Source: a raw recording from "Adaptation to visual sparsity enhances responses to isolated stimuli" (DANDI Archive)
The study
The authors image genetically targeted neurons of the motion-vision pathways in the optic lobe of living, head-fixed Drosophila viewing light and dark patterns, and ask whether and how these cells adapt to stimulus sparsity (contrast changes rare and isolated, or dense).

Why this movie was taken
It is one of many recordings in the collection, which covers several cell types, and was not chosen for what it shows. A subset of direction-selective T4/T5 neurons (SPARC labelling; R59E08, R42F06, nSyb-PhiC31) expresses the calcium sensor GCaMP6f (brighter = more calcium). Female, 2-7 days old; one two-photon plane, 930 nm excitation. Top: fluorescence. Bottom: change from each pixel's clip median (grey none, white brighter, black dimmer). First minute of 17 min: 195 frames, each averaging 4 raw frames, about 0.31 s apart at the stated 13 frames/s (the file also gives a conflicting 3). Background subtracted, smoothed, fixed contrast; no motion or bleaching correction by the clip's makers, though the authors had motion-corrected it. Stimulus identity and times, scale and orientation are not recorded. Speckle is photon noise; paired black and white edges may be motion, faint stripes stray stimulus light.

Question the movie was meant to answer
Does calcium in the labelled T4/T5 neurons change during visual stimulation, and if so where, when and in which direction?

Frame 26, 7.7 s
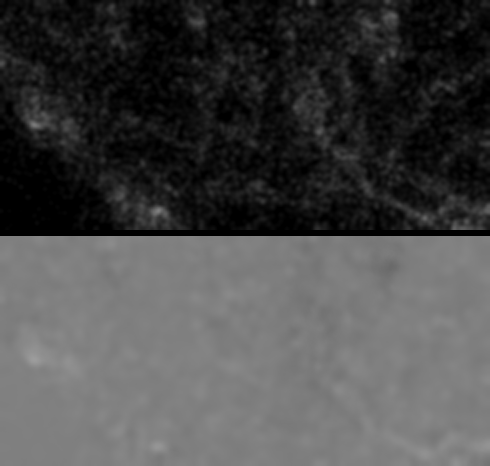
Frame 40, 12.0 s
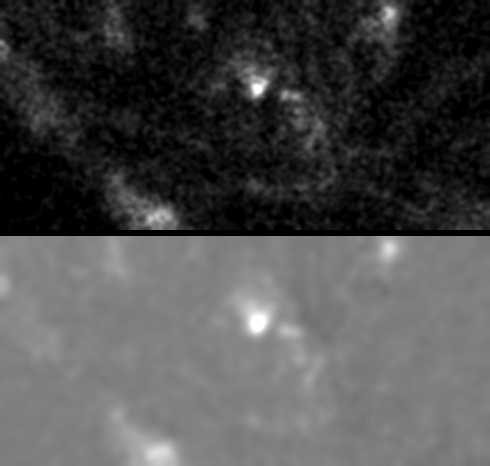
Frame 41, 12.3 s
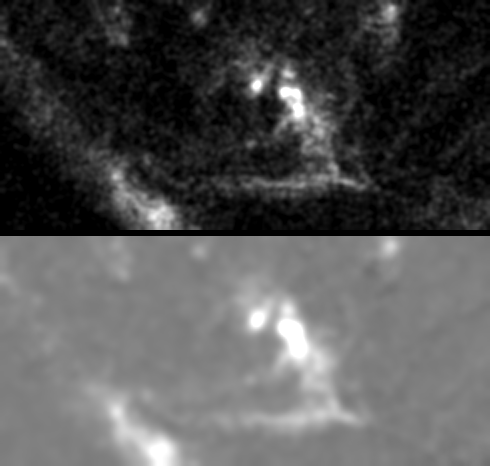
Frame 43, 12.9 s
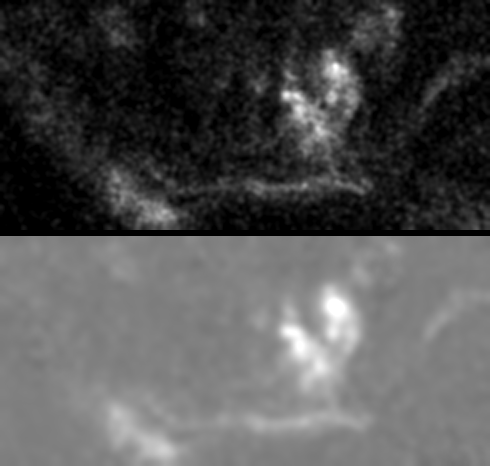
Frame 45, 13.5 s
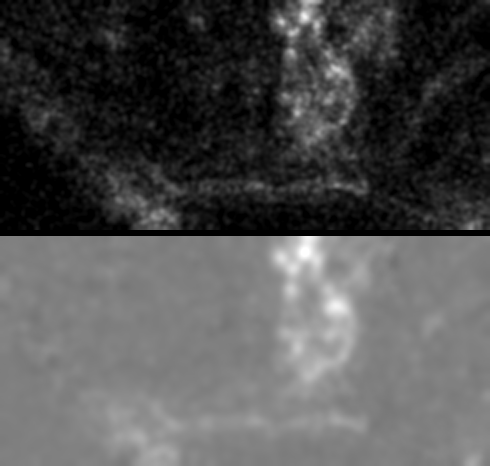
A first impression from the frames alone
One neurite path is active about every 24 s, roughly every second episode. Seen: the short segment that brightens at 0.6-1.5 s lies at the upper stretch of the oblique neurite that lights at 24.6-26 s and again near 49.2 s, each time with signal toward the strands and far corner. The intervals are both close to 24 s. The path stays dark around 12-13 s and 34-38 s, when other neurites are active. The notes described the first event as an isolated segment and reported only an 11-12 s rhythm. Inference: this path may respond to every second stimulus epoch, as a cell preferring one of two alternating directions or contrast polarities would. The alternative is a longer stimulus sequence that reaches its receptive field only once per cycle. Three events, the first at recording onset and weak, cannot establish a period.

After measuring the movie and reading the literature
A fly nerve path active after screen darkening
In one minute of film, a nerve-fibre path in a fly's motion-vision centre lit up strongly twice, about 24 seconds apart, each time as the screen finished darkening and never as it brightened, but two events cannot show why.

T4 and T5 are the first direction-selective cells of the fly's motion pathway; T4 answers moving light edges and T5 moving dark ones (established; PMC7069908). The first reader saw one neurite path active roughly every second episode and guessed a preference for one of two alternating stimuli. First, what could not be tested: the other 16 minutes and the stimulus log are unavailable, and two strong events do not establish a period (circular-shift p = 0.056). 

What is seen: the two strands and corner rise 3.6- to 4.2-fold above baseline near 26 s and 1.5- to 1.7-fold near 50 s, with little during the activity near 12 and 35 s. The same image recurs, correlation 0.79, though the junction is brighter the second time. The opening 'event' is a weak glow lasting until about 8 s, so two of three claimed events hold. The upper path is not dark at 12-13 s because another arbor overlaps it. 

The movie contains a trace of the stimulus: light outside the tissue ramps up and down with the same timing in another fly (r 0.93). The path answered both darkening ramps and neither complete brightening ramp. In the second fly, activity crosses the field in one order for the first light-dark pair and in reverse for the next, which suggests edges; the main movie does not show this order. 

Three results limit the polarity reading. Tiles answering both darkenings only (48 of 476, nearly all this path) are about as many as those showing pairings without a polarity meaning (38 and 42). A polarity index separates pixels little better than arbitrary groupings, and in the second fly direction separates better. And both responses rise at or after the end of the ramp, which one receptive field crossed from opposite sides should not do (all). Several OFF neurites in a bundle, a slow response to darkness, or chance pairing remain possible. 

Processing is unlikely to produce it. The fluorescence panel, not only the median-subtracted one, shows both events; background subtraction and stray light amount to residual changes of a few raw units against rises of over 100; shifts are at most 1.6 px. The one-minute excerpt could, however, make a chance pairing look periodic. 

I conclude that activity linked to darkening is the best reading, at about 0.6, compatible with known T5 behaviour. The reader's polarity option is favoured over alternating direction, but not proved. Cell identity and cause are untested. Nothing new about the cells is established; the source paper could not be opened and its abstract already separates ON and OFF direction-selective neurons.

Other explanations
1) Slow or delayed response to darkness, not to an edge. For: both events rise at the end of dimming, while the screen is dark; the weak opening glow also occurs in darkness. Against: the path decays during continued darkness. About 0.15 (within the OFF total). 
2) Chance pairing of different cells with single-epoch preferences, no polarity meaning. For: pairing counts near equal, p = 0.056, junction differs. Against: template correlation 0.79. About 0.3. 
3) Alternating direction, one epoch each (the reader's other option). Against: in 667 direction reverses between pairs, not between successive ramps; in the main movie itself this order could not be shown. About 0.05. 
4) Longer sequence reaching the field once per cycle. Against: light and dark sweeps of a pair appear to cross the same field. Not excluded here. About 0.1 (overlaps rival 2). 
5) Plane movement, stray light, splice or processing. Stray light changes a few raw units and is low during the events; shift at most 1.6 px. Below 0.03. 
6) The opening event as a third cycle or an onset transient. Cannot tell; 667 also has a component active at 0-8 s.

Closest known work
Nearest: PMC7069908 (opened at passages), a review reporting from Maisak et al. 2013 that T4 answers moving ON edges with little OFF response and T5 the reverse. Same: polarity-selective calcium responses. Differs: known stimuli, T4- and T5-specific lines. Left as new: nothing established; only a two-event example with stimulus timing recovered from stray light. 
PMC5582866 (opened at passages): T4/T5 polarity split and direction selectivity about 0.8. Differs: our path answered two dark ramps of probably opposite direction. 
PMC8371135 (opened at passages): contrast-opponent T5 receptive fields; related mechanism only. 
PMC6917495 (not opened; search abstract only): T5 whole-cell direction selectivity.

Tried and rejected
Cannot be run here: autocorrelation over 17 min and alignment to the stimulus log. Main-movie lag maps gave no agreement within pairs (pixel r -0.56 and -0.38; x-bin -0.38 and -0.16) and, for OFF1/OFF2, a positive r of 0.80 where reversal predicts negative; the direction reversal rests on 667 only. Planar lag fits were poor in the main movie (R2 0.01-0.25). Across windows, 667 peak amplitudes correlate more within a pair (0.45, 0.33) than between the two darkenings (-0.13), against polarity dominance there. Component pairing: same polarity 4, same pair 4, other 4 of 12 two-window components in both movies, the chance split. My earlier use of the bimodal polarity index as support is withdrawn after a check. Trapezoid fit to the 667 corner failed (contaminated by a bright cell); robust noise in inactive pixels was used instead. A check stopped on a script error and was rerun as a check.

